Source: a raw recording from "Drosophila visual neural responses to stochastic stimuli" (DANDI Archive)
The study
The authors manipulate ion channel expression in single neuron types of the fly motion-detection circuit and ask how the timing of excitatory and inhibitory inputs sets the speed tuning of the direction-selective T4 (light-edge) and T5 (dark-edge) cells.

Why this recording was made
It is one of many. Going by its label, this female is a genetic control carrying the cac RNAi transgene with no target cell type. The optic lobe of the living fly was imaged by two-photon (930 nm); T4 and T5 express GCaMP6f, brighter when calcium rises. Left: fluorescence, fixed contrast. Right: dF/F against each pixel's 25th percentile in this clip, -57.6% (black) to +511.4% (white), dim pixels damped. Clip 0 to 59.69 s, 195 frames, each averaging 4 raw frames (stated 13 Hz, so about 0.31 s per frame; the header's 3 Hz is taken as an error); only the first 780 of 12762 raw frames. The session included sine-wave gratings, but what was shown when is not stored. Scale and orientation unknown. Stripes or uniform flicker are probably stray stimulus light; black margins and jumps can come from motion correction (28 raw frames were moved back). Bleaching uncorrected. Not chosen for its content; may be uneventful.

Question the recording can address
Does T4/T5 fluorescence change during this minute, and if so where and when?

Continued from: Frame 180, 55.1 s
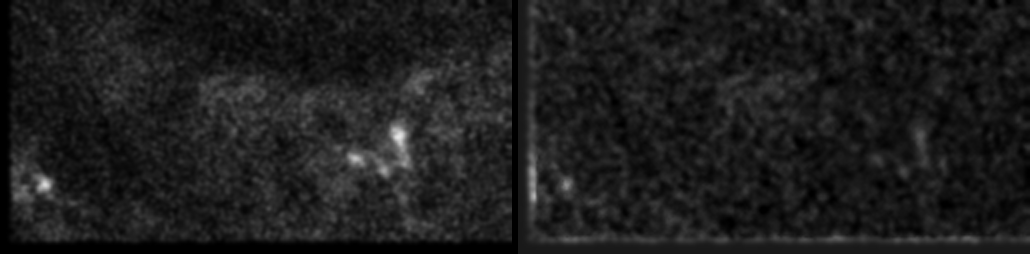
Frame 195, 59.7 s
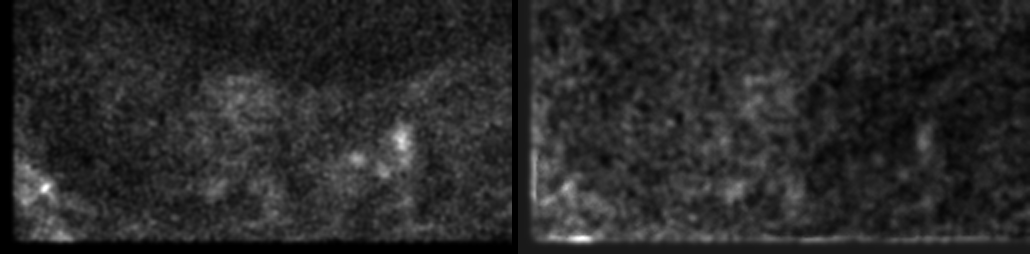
The T4/T5 neuropil is mostly quiet, then gains calcium far from the far end as the clip closes. One border patch, in the stretch the waves of 34.8 and 46.8 s crossed, rises at 56.6 s and is gone by 57.2 s. From 57.5 s the unlabelled tissue brightens again, as near 8.6 and 32.9 s. A focus deep to the border patch lights at 57.8 to 58.8 s while the main cluster keeps its spots. At 59.1 s the patch becomes bright and streaked, with a weaker column running inward; by 59.7 s it is diffuse, but deep foci stay raised. The column again suggests branches at several depths sharing one region of visual space.

The deep focus followed by the border patch repeats the order of 9.2 to 10.8 s at nearly the same places, about 49 s later and again under brightening. Light increases about 24 s apart and a response pattern that returns after about 49 s fit a fixed cycle of light and dark edges in two directions, with the next cycle just beginning. That would explain why no sweep enters from the far end here.

The near cluster's resting spots blur at 56.6 s and nearly vanish at 59.1 s, then return, so a focal shift probably exaggerates both patch rises; the deep focus at 58.2 s is stronger evidence for calcium entry. Tissue by the compact spot also brightens, but beside a correction margin.

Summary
T4 and T5 turn differently timed excitatory and inhibitory inputs on their dendrites into calcium responses selective for the direction of moving light or dark edges. This fly carries cac RNAi with no target cell type, so transmitter release should be normal.

The neuropil starts near rest, then alternates quiet spells with local calcium bouts. A small cluster peaks at 1.5 to 2.2 s. Four ordered sweeps follow. At 11.4 to 14.5 s and, more weakly, 23.7 to 25.8 s activity passes between neighbouring groups toward the far end, where the field cuts the neuropil off. At 32.9 to 35.4 s and 45.5 to 47.7 s it travels along the neuropil border away from the far end. Slower activity follows near the cluster at 36.9 to 40.6 s and 49.2 to 52 s, and a deep focus and border patch light at 57.8 to 59.7 s, as they did at 9.2 to 10.8 s.

Unlabelled tissue brightens with the first and third sweeps and darkens with the second and fourth, probably through stray screen light. Light edges and dark edges crossing the receptive fields in two directions are therefore the likeliest cause, but the stimulus is not stored, and tissue shifts and refocusing distort response strength.

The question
Yes, T4/T5 fluorescence changes, repeatedly and locally. The best evidence is the four sweeps, each an ordered passage of about 2 to 3 s, while sideways tissue movement is too small, or runs the wrong way, to carry them. Other control flies show ordered sweeps at matching times, so these are almost certainly responses to a shared stimulus. A slow rise in dF/F across the whole field at about 9 to 21 s and 33 to 48 s is mostly stray light, not calcium. A large correction shift makes the end of the first sweep uncertain in size and speed, and the rises at 17.8 and 59.1 s are confounded by movement or refocusing. The movie cannot identify the stimulus, or measure direction selectivity, speed tuning or any RNAi effect.

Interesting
First, opposite sweeps use different strips: a deeper one for travel toward the far end, the border one for travel away. Activity maps of same-direction sweeps resemble each other (correlations 0.48 and 0.37), while opposite ones do not (-0.13 to 0.03). In known anatomy T4/T5 axons with opposite preferences end in different lobula plate layers (PMC7069908). I am confident of the opposed travel, moderately so of the layer reading, since focus also changes. Aligning stimulus records and labelling single subtypes would test it.

Second, each strip answers once as the screen brightens and once as it darkens, probably T4 then T5 sharing a layer. Activity seems to return after about 49 s, matching four edges about 12 s apart. Moving-edge sets are commonly shown first to pick out T4 and T5 terminals (PMC13211874). Confidence is moderate; imaging T4 and T5 separately would decide.

Third, border patches and deeper processes brighten together at 34.8 and 46.8 s, less surely at 59.1 s. They may be branches at several depths sharing one region of visual space. Confidence is low to moderate, because stray light and refocusing add to the diffuse part. Sparse labelling with volumetric imaging and receptive-field mapping could decide.

